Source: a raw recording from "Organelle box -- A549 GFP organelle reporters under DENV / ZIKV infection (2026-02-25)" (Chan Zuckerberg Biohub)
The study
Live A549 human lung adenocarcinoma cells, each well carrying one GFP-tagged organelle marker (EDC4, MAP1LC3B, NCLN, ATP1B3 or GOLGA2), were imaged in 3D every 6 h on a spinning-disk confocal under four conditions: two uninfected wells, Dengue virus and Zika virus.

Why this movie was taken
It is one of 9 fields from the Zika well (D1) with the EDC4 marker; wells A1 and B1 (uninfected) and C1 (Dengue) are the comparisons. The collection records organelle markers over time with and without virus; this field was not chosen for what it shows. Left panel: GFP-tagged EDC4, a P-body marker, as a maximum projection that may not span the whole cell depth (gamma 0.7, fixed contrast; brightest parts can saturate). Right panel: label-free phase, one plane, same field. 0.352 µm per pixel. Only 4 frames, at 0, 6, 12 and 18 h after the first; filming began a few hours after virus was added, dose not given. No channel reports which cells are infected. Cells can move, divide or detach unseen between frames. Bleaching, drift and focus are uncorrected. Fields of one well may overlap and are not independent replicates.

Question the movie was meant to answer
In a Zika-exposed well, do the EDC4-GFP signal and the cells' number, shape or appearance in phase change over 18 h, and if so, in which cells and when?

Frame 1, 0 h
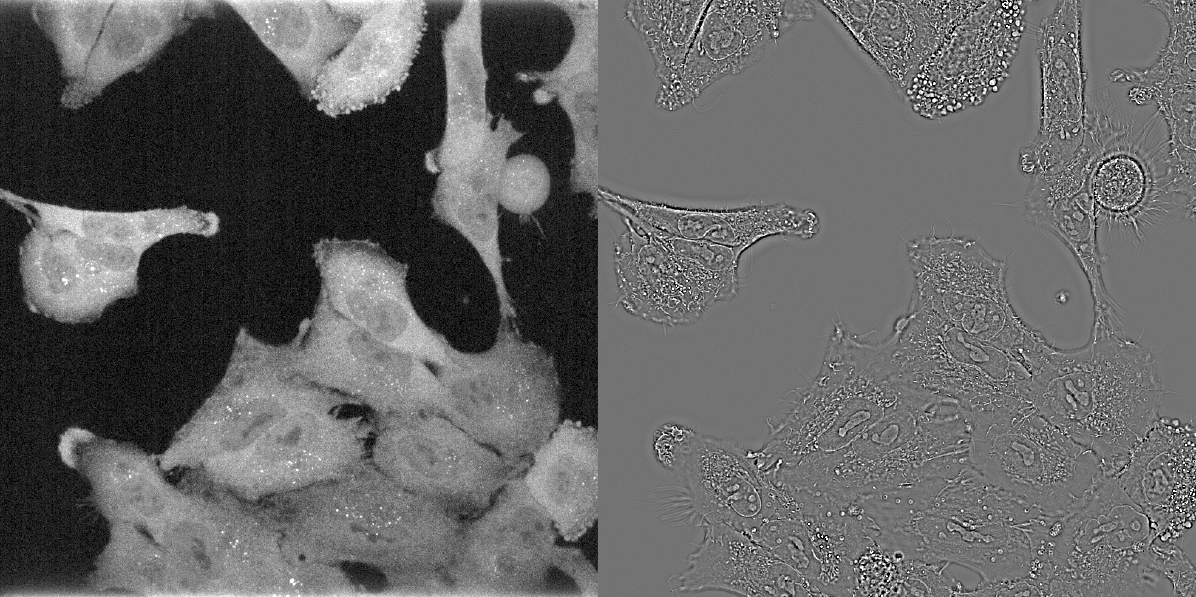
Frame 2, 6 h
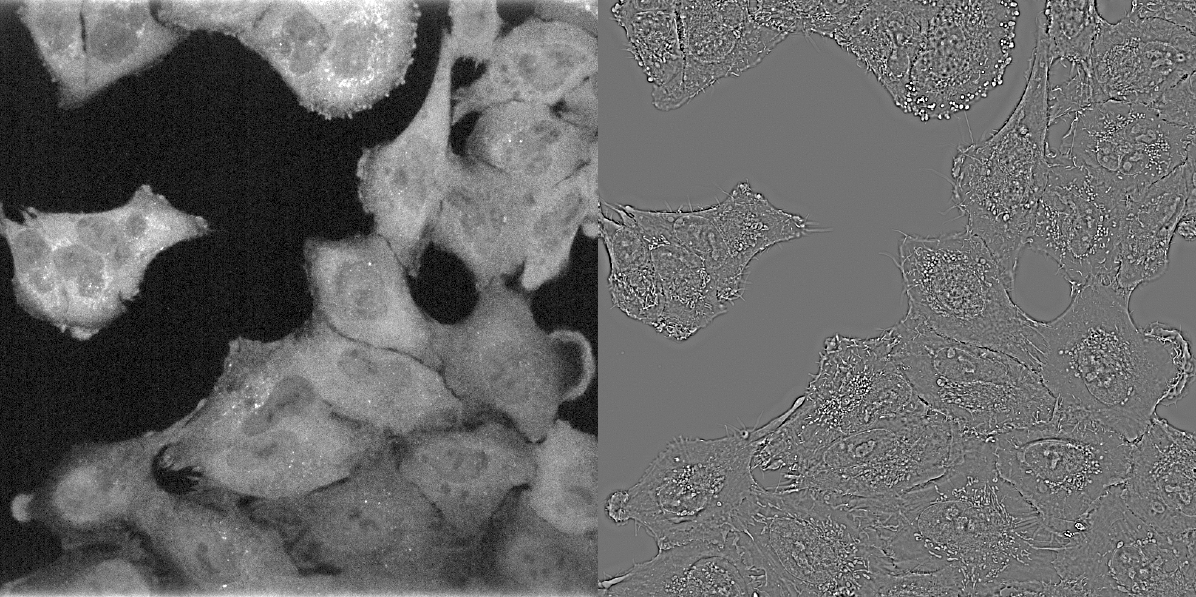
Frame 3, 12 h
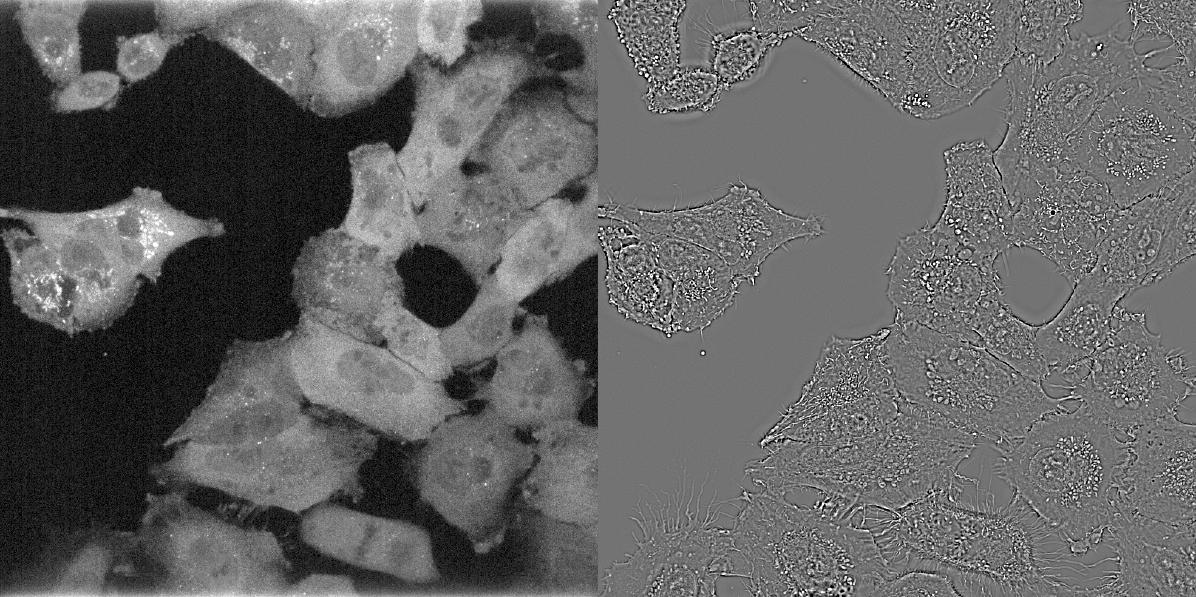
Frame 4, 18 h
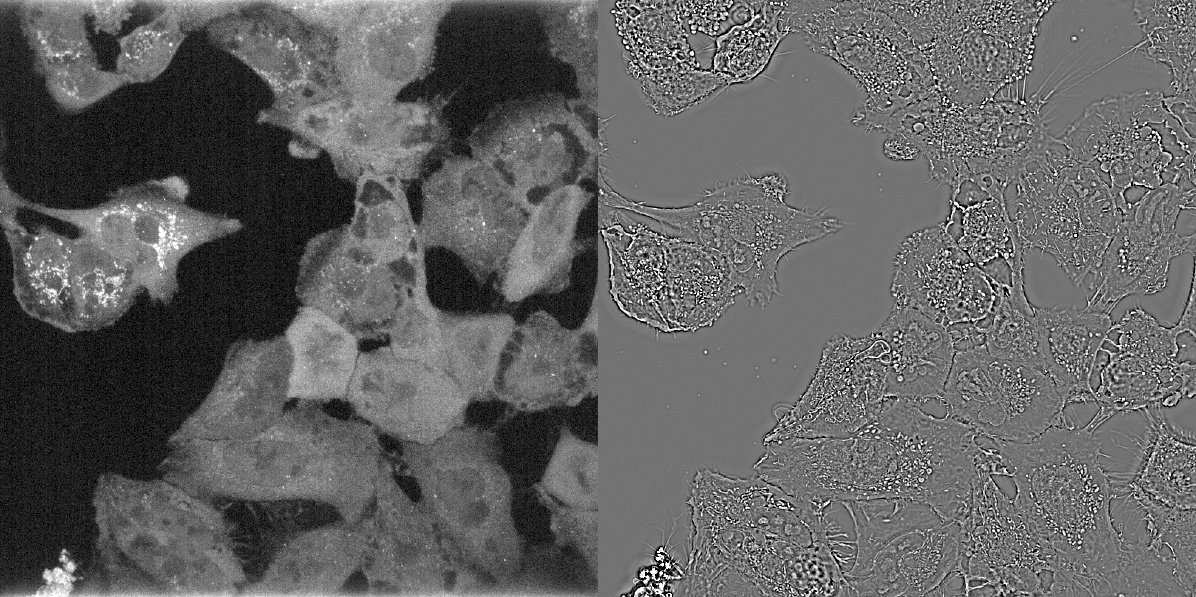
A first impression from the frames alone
Coarse EDC4-GFP clusters build up in one small group of neighbouring cells and overlie phase-bright granules. Seen: a few small bright spots at 0-6 h become dense, coarse, bright clusters beside the nuclei at 12 h and crowd them at 18 h (about 20 to 165 µm² by the earlier notes), while the group's diffuse EDC4 dims. Most island cells do nothing similar. Known: P-bodies are usually submicron, and flaviviruses tend to reduce or redistribute them, so growth to several µm² is not the expected result. Inference: EDC4-GFP could be delivered to lysosomes or autophagic compartments, or be condensing abnormally, or the signal could be lipofuscin-like autofluorescence. One uninfected field also has such cells, so the effect is not Zika-specific. The point of interest is the shared, progressive onset in adjacent cells, which could reflect shared ancestry, a local infection focus or sparse local density.

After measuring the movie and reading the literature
P-body marker clumps in one cell group
In all three cells of one small group in a Zika-exposed well, a fluorescent marker for RNA granules (P-bodies) built up into coarse clumps beside the nuclei between 6 and 18 hours, but an equally large accumulation in an uninfected well means no link to the virus is shown.

What these movies cannot test comes first: which cells are infected, whether the clumps are lysosomal, and whether they are EDC4 or autofluorescence. No blind count of GFP-poor zones in controls was made.

EDC4 is a scaffold of P-bodies, small membrane-free RNA granules. In this Zika-exposed well most cells carry diffuse EDC4-GFP with few fine dots. In one group at the left edge, 3 of 3 cells change: only small spots at 0 and 6 h, then coarse, branching clusters beside the nuclei at 12 and 18 h. Spot area at a strict threshold is 23, 12, 75 and 169 um2; relative to the local diffuse signal it is 29, 17, 112 and 291 um2. Island cells in the same frames do not rise steadily (68, 35, 24, 48 um2). The build-up is real. It is not confined to the group: top-left cells go from 3 to 68 um2, while a top-middle region stays level from 6 h.

The GFP image is a maximum projection that may miss part of the depth. It can pile granules from several planes into one clump, or reveal granules that were out of range earlier. That could inflate the growth in a thickening cell; it is unlikely to explain it wholly, since the flat right-hand cell shows it too. Six-hour gaps hide the onset.

The clusters sit on phase-bright pixels slightly more than chance at 6, 12 and 18 h (p=0.002), which hints at vesicles. But the overlap is largest at 6 h, before the clusters, and falls as they grow, and edges give a similar result in other cells.

In 1 of 3 cells a clear GFP-poor round zone lies beside a bean-shaped nucleus (core/ring 0.72 to 0.59). Zika builds a compartment in this position, but the identity is inferred. Whether the zone precedes the clusters is unresolved, because the measured spot fraction close to it does not rise.

The virus link is weak by count. Strong accumulation occurs in 1 of 2 Zika fields, 1 of 3 uninfected and 0 of 1 Dengue, with equal peaks of 155 and 165 um2 in the Zika and uninfected fields. The uninfected granules look different: scattered, round and bright from the start. That is one example, and a phase-plane difference could explain their poor phase match.

I put Zika as the cause at 35% and a vesicular compartment at 50%. No paper accompanies the data, and limited searches found no match. Staining for viral protein, LAMP1 and DDX6, plus unlabelled cells and a blind count, would decide.

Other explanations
1. Cell state or clone unrelated to virus (reporter aggregation, storage, stress). For: B1 uninfected pair 95, 228, 216, 222 um2 with dim cytoplasm; shared onset in neighbours. Against: those granules are round, scattered, bright from frame 1, and off phase-bright pixels at 6-18 h (p=0.75, 0.27, 0.76), though p=0.03 at 0 h, and a different phase plane in that well could explain the mismatch. The B1 rise from 0 to 6 h is confounded by the cell entering the crop. About 45%. 
2. True enlarged P-bodies or abnormal condensates. For: the tagged protein; no test against. Against: branching shape, weak phase overlap. About 25%. 
3. Autofluorescence (lipofuscin, lamellar bodies). For: phase overlap, saturation. Against: onset within 6 h; similar-looking phase granules in island cells stay dark, judged by eye only. About 20%. 
4. Cell thickness or focal plane. For: lower-left cell refractile at 12-18 h. Against: the flat right-hand cell shows it. About 10%. 
5. Gamma, bleaching, saturation or whole-field focus drift. Against: relative threshold gives the same rise and island spots do not rise. Under 5%. 
Rivals overlap, so the figures do not sum to one.

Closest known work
Nearest opened: PMC13517270 (passages read). Zika replication compartment: large, usually toroidal, ER-rich, beside the nucleus, in SNB-19 and HEK293T cells. Same: position of the GFP-poor zone. Differs: virus shown by staining; no P-body marker in the passages read. Left as new: only the build-up of EDC4-GFP clusters, with no virus or organelle marker. 
PMC6613768 (passages read): Zika and stress-granule proteins; YB1, also found in P-bodies, localises to replication complexes. Its reference list includes a 2007 West Nile/dengue paper whose title reports interference with P-body assembly (not opened). Differs: no EDC4 match. 
PMC12265164 (opened; P-body terms not found). 
Openings only, not opened: PMC8699624 and PMC10754076 (perinuclear flavivirus compartments), PMC9987799 (EDC4 in P-body assembly).

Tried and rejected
Whole-field spot area with light smoothing: dominated by noise and bright image edges; replaced by an eroded mask, which still picks up rims and debris, and whose negative tail is as large as the spot area in quiet fields. Fieldwise comparison of wells rejected: single wells, few cells drive each total. Panel offset of 1-2 px found in a check and corrected in a check. GFP/phase correlation is not specific to clusters: best value 0.20 in top-left cells at 0 h, before clusters, against 0.15-0.22 in the group. Positive control for the spot measure: B1 granular cells read 216-228 um2 at 6-18 h. Zone measure at 0 h landed outside the zone and is unused. Spot bins around the ZIKV_8 zone give no consistent collar (12-18 px: 0.044, 0.035, 0.051; 24-30 px: 0.009, 0.010, 0.117 at 6, 12, 18 h). The phase test was not run on the island, A1, Dengue or ZIKV_8. Folders not opened by me (other3, other9) were left unread to keep to the five-movie limit.

